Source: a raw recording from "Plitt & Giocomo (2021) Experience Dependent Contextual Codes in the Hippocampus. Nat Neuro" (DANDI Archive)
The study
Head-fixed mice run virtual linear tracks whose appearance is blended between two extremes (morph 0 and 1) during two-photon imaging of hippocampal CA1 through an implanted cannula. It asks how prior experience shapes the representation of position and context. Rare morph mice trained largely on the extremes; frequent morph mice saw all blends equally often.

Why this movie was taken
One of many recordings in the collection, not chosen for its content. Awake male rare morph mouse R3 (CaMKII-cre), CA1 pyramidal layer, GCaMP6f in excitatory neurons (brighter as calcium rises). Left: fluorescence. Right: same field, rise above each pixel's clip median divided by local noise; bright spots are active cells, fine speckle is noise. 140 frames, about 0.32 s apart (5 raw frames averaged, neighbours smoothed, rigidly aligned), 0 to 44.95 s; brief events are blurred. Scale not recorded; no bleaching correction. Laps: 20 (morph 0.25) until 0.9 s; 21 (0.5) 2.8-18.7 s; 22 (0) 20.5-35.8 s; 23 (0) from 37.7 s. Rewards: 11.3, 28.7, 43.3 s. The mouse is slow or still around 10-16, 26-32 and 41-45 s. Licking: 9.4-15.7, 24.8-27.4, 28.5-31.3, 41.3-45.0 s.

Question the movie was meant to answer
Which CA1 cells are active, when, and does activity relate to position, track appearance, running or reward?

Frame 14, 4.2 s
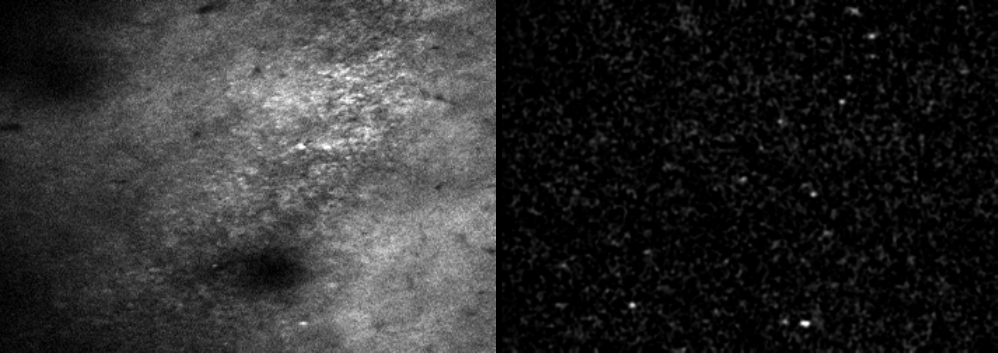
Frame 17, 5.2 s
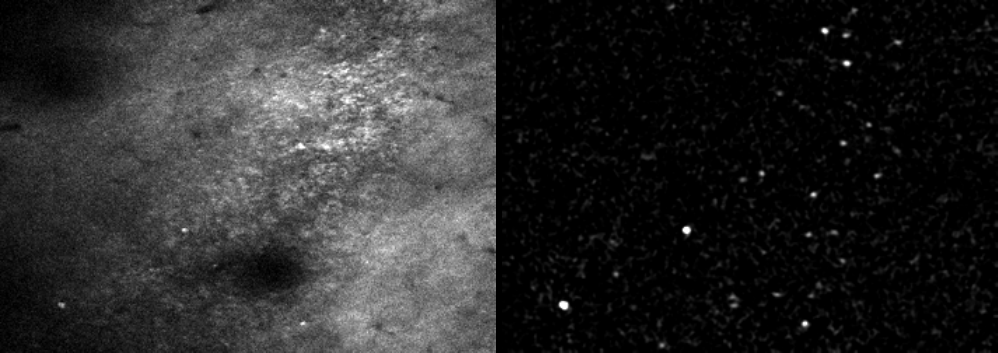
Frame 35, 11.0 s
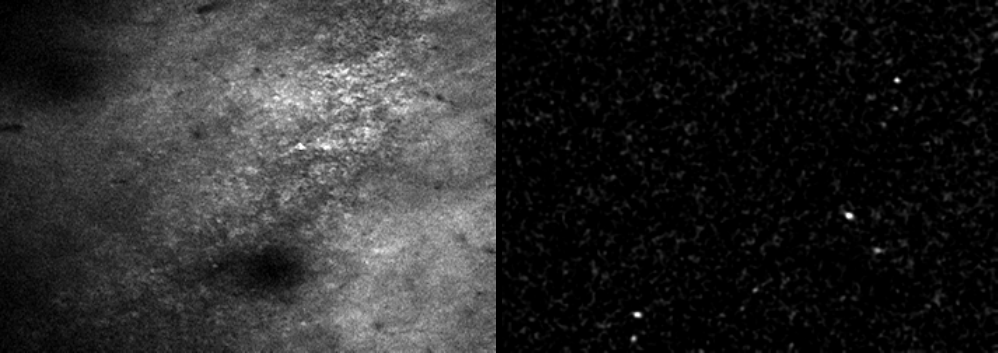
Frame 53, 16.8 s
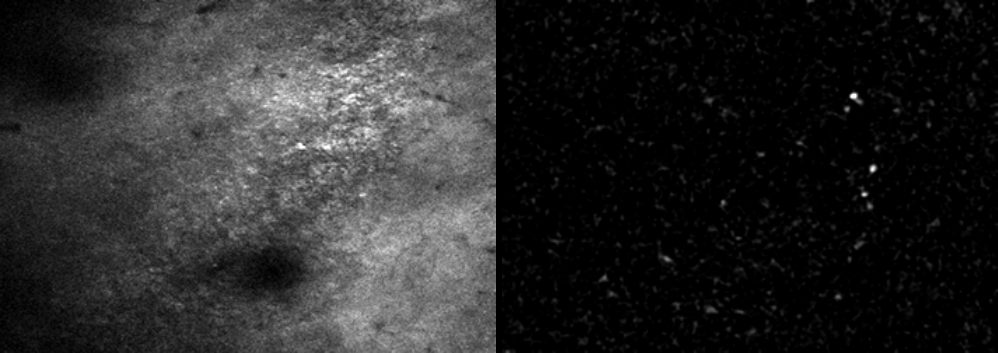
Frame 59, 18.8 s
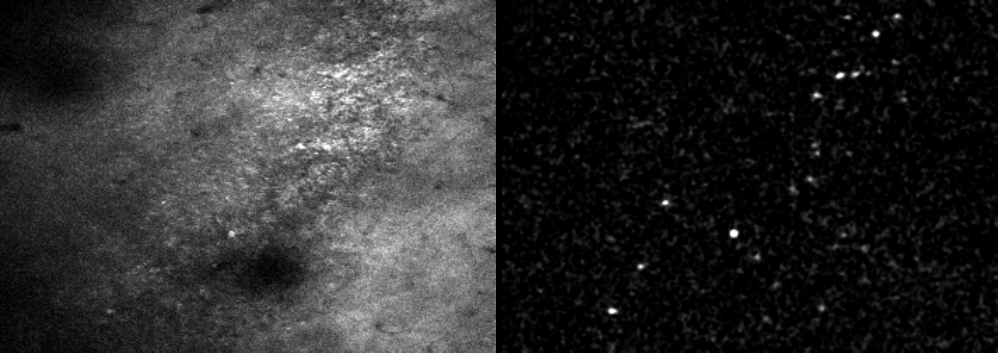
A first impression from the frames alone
The between-lap sequence is kept to within about a frame after morph 0.25 and morph 0 laps, but a different one follows the morph 0.5 lap. Seen: at about 0.1 s after lap end (1.0 and 35.9 s) at least six sources coincide, including an outlying source past the vessel shadow. At about 1.4 s after lap end (2.3 and 37.2 s) at least six coincide again. The gap after lap 21 (19.1-20.4 s) shows a largely different set, although the notes put speed near 60 cm/s in the gaps before and after lap 21. Known: CA1 can carry retrospective signals about the route just left. Inference: the map in use, or a memory of the track just left, may continue to play out after the track ends. The background does not say what the mouse sees in the gap, so leftover scenery is the main alternative.

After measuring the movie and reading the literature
CA1 keeps the last track's map between laps
In three mice, for about a second after a virtual track ends, hippocampal cells fire in an order that goes with the track map just in use; whether this is memory or scenery still on the screen cannot be told from the movies.

One decisive test cannot be run: nothing available says what the mouse saw between laps. The record is silent, the paper could not be opened and background brightness is uninformative. The pattern is seen; its cause is untested.

When a track ends, CA1 does not reset at once. After laps 20 (morph 0.25) and 22 (morph 0), nearly the same cells fire in nearly the same order: 18 of 19 common sources peak within one frame. Eleven sources coincide at 0.1 s, where 0.7 are expected. After lap 21 (morph 0.5) the early gap set differs.

Dye decay is not enough. Onsets alone match, and among cells silent at both lap ends 6 are shared where 0.5 are expected. The plain fluorescence panel agrees. Per-pixel median subtraction cannot make pair-specific sequences. Smoothing blurs by about a frame, so the strict test starts 0.5 s after lap end.

The reader's account needs two changes. Lap 21 as a whole ran in another map than lap 22, so the gap difference is inherited from the lap. And it does not last: some mid-gap cells are common to all, and gaps 21 and 22, both leading to morph 0, converge as the next lap starts.

Across six clips, 8 of 8 same-map gap pairs (three rare-morph mice) have zero-lag r 0.42-0.82 with order kept, and 9 of 9 different-map pairs have r -0.05 to 0.34. These share laps; counted by clip, the odd gap out is correct in 3 of 3 clips, chance 1 in 36. In two clips the early gap looks back and not forward. In one R4 clip the grouping follows the map in use, not the nominal blend.

Against: for newly active cells alone the classes overlap (0.40-0.89 and -0.09 to 0.47), R1 shares only 2 such cells, three different-map pairs also keep order among few cells, and R3's other clip shows no finer link between lap end and gap. The frequent-morph mouse gave no test.

If track-specific scenery lingers, this is ordinary place coding past the track end (about 0.5). If the display is the same, it is retrospective persistence of a context map (about 0.35). The nearest paper I opened, PMC11964937, splits identical segments by trial type, yet its track ends stay correlated in most mice; previous maps returning after a switch are known from CA3 flicker (PMC5575492). What remains as new is an ordered sequence of the previous map in the gap and its handover, to be tested against the display log over whole sessions.

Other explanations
(a) Leftover, frozen or continuing track-specific scenery in the first part of the gap: about 0.5, the main rival, untested. Background brightness shows no step at gap edges, but that measure had no positive control and says nothing. Gap lengths (about 1.8-2.1 s in fast mice, 3.1 s in slow F1, about 10.7-11.6 s after some unrewarded laps) would fit a fixed delay plus a run-up stretch; inference only.
(b) GCaMP decay: contributes to the first frames; as sole cause about 0.05, because onsets and newly active cells match. It is least well excluded in R1.
(c) Generic running or reset sequence: about 0.05 as sole cause, since gap 21 differs at similar speed. It may explain the common mid-gap set. Distance and time were not separable.
(d) Chance, drift, smoothing or display: under 0.02 for the main match.
(e) Anticipation of the next track: rejected for the early gap in 2 of 2 clips that separate previous from next; possible near lap start.

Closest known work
Nearest opened: PMC11964937 (Nature 2025, passages). Same: two-photon CA1, two similar virtual tracks, separate codes for visually identical segments, a 2 s dark teleport whose activity closes a ring. Differs: beginnings and ends of its two tracks stayed correlated for most mice; here the first second after the end is still map-specific. What is left as new is an ordered previous-map sequence in the gap and its handover.
PMC5575492 (model and reanalysis of teleportation flicker, passages opened). Same: a previous map can transiently return after a switch. Differs: CA3 theta-scale flicker in place, not an ordered between-lap sequence.
PMC9065029 (passages opened). Morphed shapes and attractor-like CA1 context maps, cites Plitt & Giocomo; one environment a day, no gaps.
PMC13228374 (passages opened). Light and dark CA1 maps; no previous-track comparison in what I read.
PMC9452297 (passages opened). Virtual tracks with a 5 s inter-trial interval; no gap analysis in what I read.
Not opened (abstract openings only): PMC13616325, retrospective grid cells; PMC6751269, overlapping path segments in monkey hippocampus.

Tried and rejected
Light leak in the darkest pixels as a read-out of the screen: no gap step, no positive control, uninformative.
Long gaps to time the decay: R4 15970525's two gaps follow different maps (-0.01 to 0.23), and R1's comparator gap ends at 1.8 s, so decay cannot be timed.
F1: 1 active source in each gap in the strict window, no test.
Lap-end similarity predicting gap similarity: rho 0.81 over 17 pairs and 0.83 centred within clip (15 pairs), but pairs share laps, so these p values are not used; R3's other clip alone gives -1.
Excerpting and processing: median subtraction is per pixel and cannot create gap-pair-specific sequences; 1-2-1 smoothing spreads events by about a frame, which is why the strict window starts 0.5 s after lap end and stops at 1.2 s. Raw 15 Hz data were not available.

